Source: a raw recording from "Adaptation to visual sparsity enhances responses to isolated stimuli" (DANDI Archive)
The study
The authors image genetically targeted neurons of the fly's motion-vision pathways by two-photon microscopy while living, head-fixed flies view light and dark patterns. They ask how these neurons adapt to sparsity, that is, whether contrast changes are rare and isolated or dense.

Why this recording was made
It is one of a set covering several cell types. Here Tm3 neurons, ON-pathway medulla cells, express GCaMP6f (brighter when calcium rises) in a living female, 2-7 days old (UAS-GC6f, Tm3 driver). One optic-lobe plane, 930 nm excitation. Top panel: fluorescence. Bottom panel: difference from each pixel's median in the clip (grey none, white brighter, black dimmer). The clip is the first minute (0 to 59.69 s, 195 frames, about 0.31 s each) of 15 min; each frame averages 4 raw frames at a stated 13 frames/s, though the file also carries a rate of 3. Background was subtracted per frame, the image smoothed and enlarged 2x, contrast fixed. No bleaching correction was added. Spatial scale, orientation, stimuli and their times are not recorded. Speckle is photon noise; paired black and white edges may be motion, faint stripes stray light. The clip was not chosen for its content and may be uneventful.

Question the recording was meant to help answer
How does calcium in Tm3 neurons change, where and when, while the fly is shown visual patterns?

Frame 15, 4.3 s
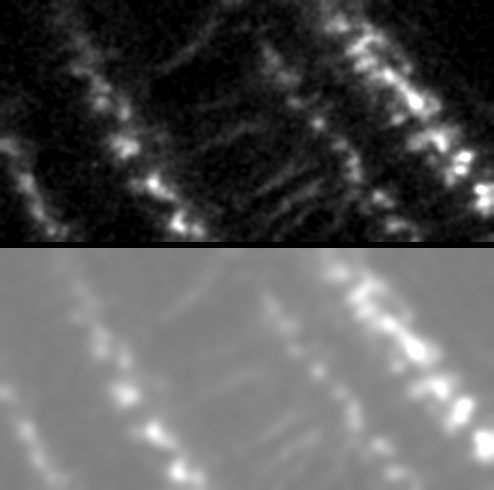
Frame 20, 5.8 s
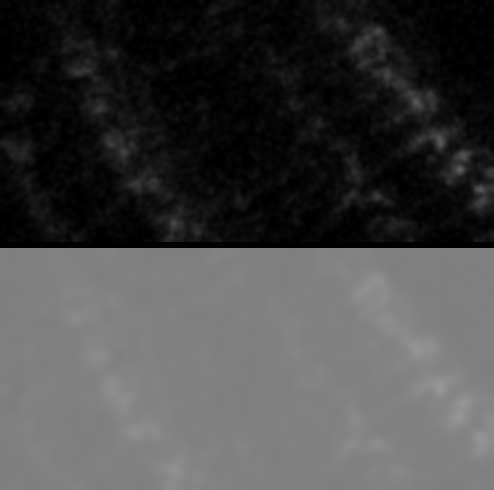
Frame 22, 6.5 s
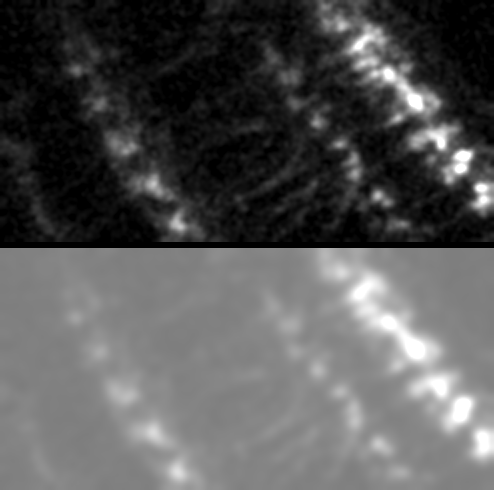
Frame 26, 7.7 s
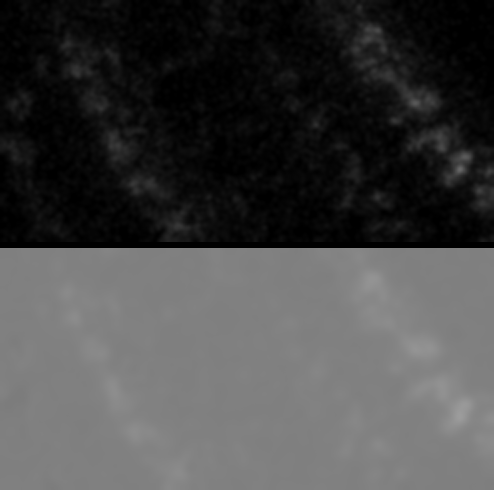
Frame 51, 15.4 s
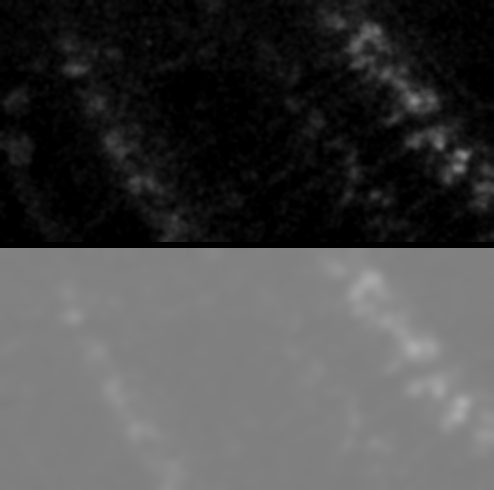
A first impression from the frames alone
Response loss over the flash series is compartment-specific: the left layers and neurites fade much more than the upper-right arbors, then recover. Seen: at 4.3 s the leftmost strand, left main band, neurites and upper-right band are all bright. At 6.5 s the strand has nearly dropped out and the upper end of the left band is weaker, while the upper-right band is as bright or brighter. At 15.1 and 16.9 s the upper-right band still responds clearly, but the neurites and strand are almost absent. Strand and neurites are strong again at 27.1, 47.7 and 55.7 s. Known: one Tm3 cell arborizes in distal layers, where L1 contacts it, and in proximal layers, where it contacts targets such as T4. Inference: the layers of one cell may adapt separately, for example through layer-specific inhibition or presynaptic scaling, leaving calcium at the probable output layer relatively spared. A uniform loss of drive would scale all layers alike. Main rivals are focus drift, saturation hiding loss in the brightest arbors, and different columns being sampled in each layer.

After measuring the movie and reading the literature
Fly neuron's calcium glow fades unevenly by layer
In both flies where it could be tested, repeated responses of Tm3 visual neurons faded more in the layer of branches nearest the visible cell bodies than in the farthest layer, as seen with a calcium-sensitive dye protein, but the protein may be too near its brightness limit in the far layer to prove that the calcium itself differs.

First, what cannot be shown. The test that the claim needs, true calcium per layer in traced columns with a known indicator ceiling and a structural marker, cannot be run on these movies. Measured by decay alone, the layer gap is small, and the claimed 'recovery' is not a recovery test.

Tm3 cells carry ON signals through the medulla to T4. In this clip they respond to seven synchronous events about 2.04 s apart, probably full-field flashes, although stimuli are not recorded. The fluorescence fade is uneven. By flashes 5-7 the left band keeps 0.35 of its first peak, the middle 0.56, the right 0.70; 29 of 29 left blocks lie below the right median. Neurites resemble the left band; strand and soma fall to 0.08-0.17 in area. In the one other testable Tm3 fly the order repeats more weakly (0.53, 0.66, 0.82; 14 of 14 left blocks). So the count is 2 of 2 flies; three other movies could not test it. The soma and strand result rests on one fly.

Processing does not explain it. Display saturation and in-plane drift are excluded. Averaging four raw frames with no fade would give 0.83-1.34, so it cannot make the main-movie loss, but it can distort ratios, and the second fly's right band may not fade at all. The one-minute excerpt is why recovery is untested: the later events spread across the field in differing order and are probably moving stimuli.

Is it calcium or the indicator? Against a real difference: a simulated common calcium loss to 0.55, with an assumed ceiling of dF/F 22, gives peaks of 0.36 and 0.75, close to left and right; inversion with a ceiling of 20 gives 0.44 and 0.49; in decay windows left, middle and right are 0.26, 0.29 and 0.38, and no right block exceeds the highest left block. For it: left pixels matched at dF/F 16-30 fade to 0.34-0.36 against 0.70; decay keeps the order in 27 of 29 and 14 of 14 left blocks; and event-timing-matched pixels differ in 27 of 27 bins. I put a real difference at about 48%, saturation of a common fade at about 40%.

Mechanism is untested: inhibition, presynaptic scaling or uneven voltage-to-calcium conversion. Layer names are inferred. The nearest opened paper is PMC4205119, terminal-dependent adaptation in fish bipolar cells. What would be new is the Tm3 layer gradient, if a remembered Tm3 study that I could not open does not already hold it. The source paper was not found.

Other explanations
(1) Common calcium fade plus GCaMP6f saturation in the brighter bands (about 40%). For: simulation with an assumed ceiling of dF/F 22, Hill 2.27 and a common late calcium of 0.55 gives late/first peak 0.36 at peak dF/F 11.3 and 0.75 at 20.6, close to the left (0.35 at about 12.9) and right (0.70 at about 18) bands (observed peaks). Hill inversion with ceiling 20 gives 0.44 left, 0.49 right at flash 7. Right is flat at 13-14 for flashes 1-3 in the second fly. The gap shrinks in decay. Against: that simulation gives decay ratios 0.36 and 0.61, higher than observed 0.26 and 0.38; ceilings of 25-50 leave 0.47-0.52 left and 0.64-0.77 right; left hot spots at dF/F 16-30 fade fully. No ceiling was measured. The flash-by-flash rotation of left against right does not decide, since slow indicator decay can preserve compressed peaks.
(2) Different columns per layer (about 7%). Timing-matched bins differ 27 of 27, but columns were not traced. Fully open for strand and soma: their timing lies later than the right band in view.
(3) Focal drift or motion (under 5%): stable resting F and pattern; no structural channel to close it.
(4) Expansive calcium entry in soma and strand: a power-like map from the left band (exponent 2.1-2.2) gives R2 0.93-0.96, though flash 2 falls below it. Likely for those parts, in 1 fly.

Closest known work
Nearest opened: PMC4205119 (passages), fish retinal bipolar cells: terminals differ in calcium gain, kinetics and contrast adaptation by size, and small and large terminals of the same cell differ in calcium signals. Same idea; differs in animal and cell, and has single-cell evidence that this movie lacks. Left as new: only a layer gradient of fade in fluorescence of the Tm3 population, 2 flies. PMC13211874 (passages): fly C2/C3 feedback neurons, flash responses larger in M1 than in other layers with similar kinetics; C2 silencing alters Mi1. Same layer-wise flash imaging, other cells, no fade over repeated flashes in passages read. PMC11450186 (passages): Tm9 luminance gain; no Tm3 layer comparison seen. PMC5435463 (passages): L1 to Tm3 to T4 anatomy. From memory, NOT read: a 2016 Cell study of subcellular voltage and calcium in L1, Mi1 and Tm3 (tried PMC5606228, not in the open collection) and Matulis et al. 2020 (PMC7003801, not open; in the references of PMC11450186). The former may already report layer-dependent Tm3 calcium.

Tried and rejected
Display saturation (rejected: unsaturated pixels give the same ratios). In-plane drift (rejected). Four-frame averaging and flash phase: with no fade, simulated late/first peaks range 0.83-1.34, so averaging cannot give 0.35 or 0.70 in main, but it can shift ratios by tens of percent; the right band of the second fly (0.82) may therefore not fade at all. Static left-to-right map (Hill R2 about 0.91, positive residual at nearly every peak; not decisive, see rivals). Soma/strand first-flash response as general (not repeated). rec_16123669 as a replicate (local-baseline amplitudes of the bright band negative for several flashes). My first filing put real layer adaptation at 60%; the new simulation and decay block counts lowered it. Ten searches, several returning unrelated papers, so absence from print is weakly tested.

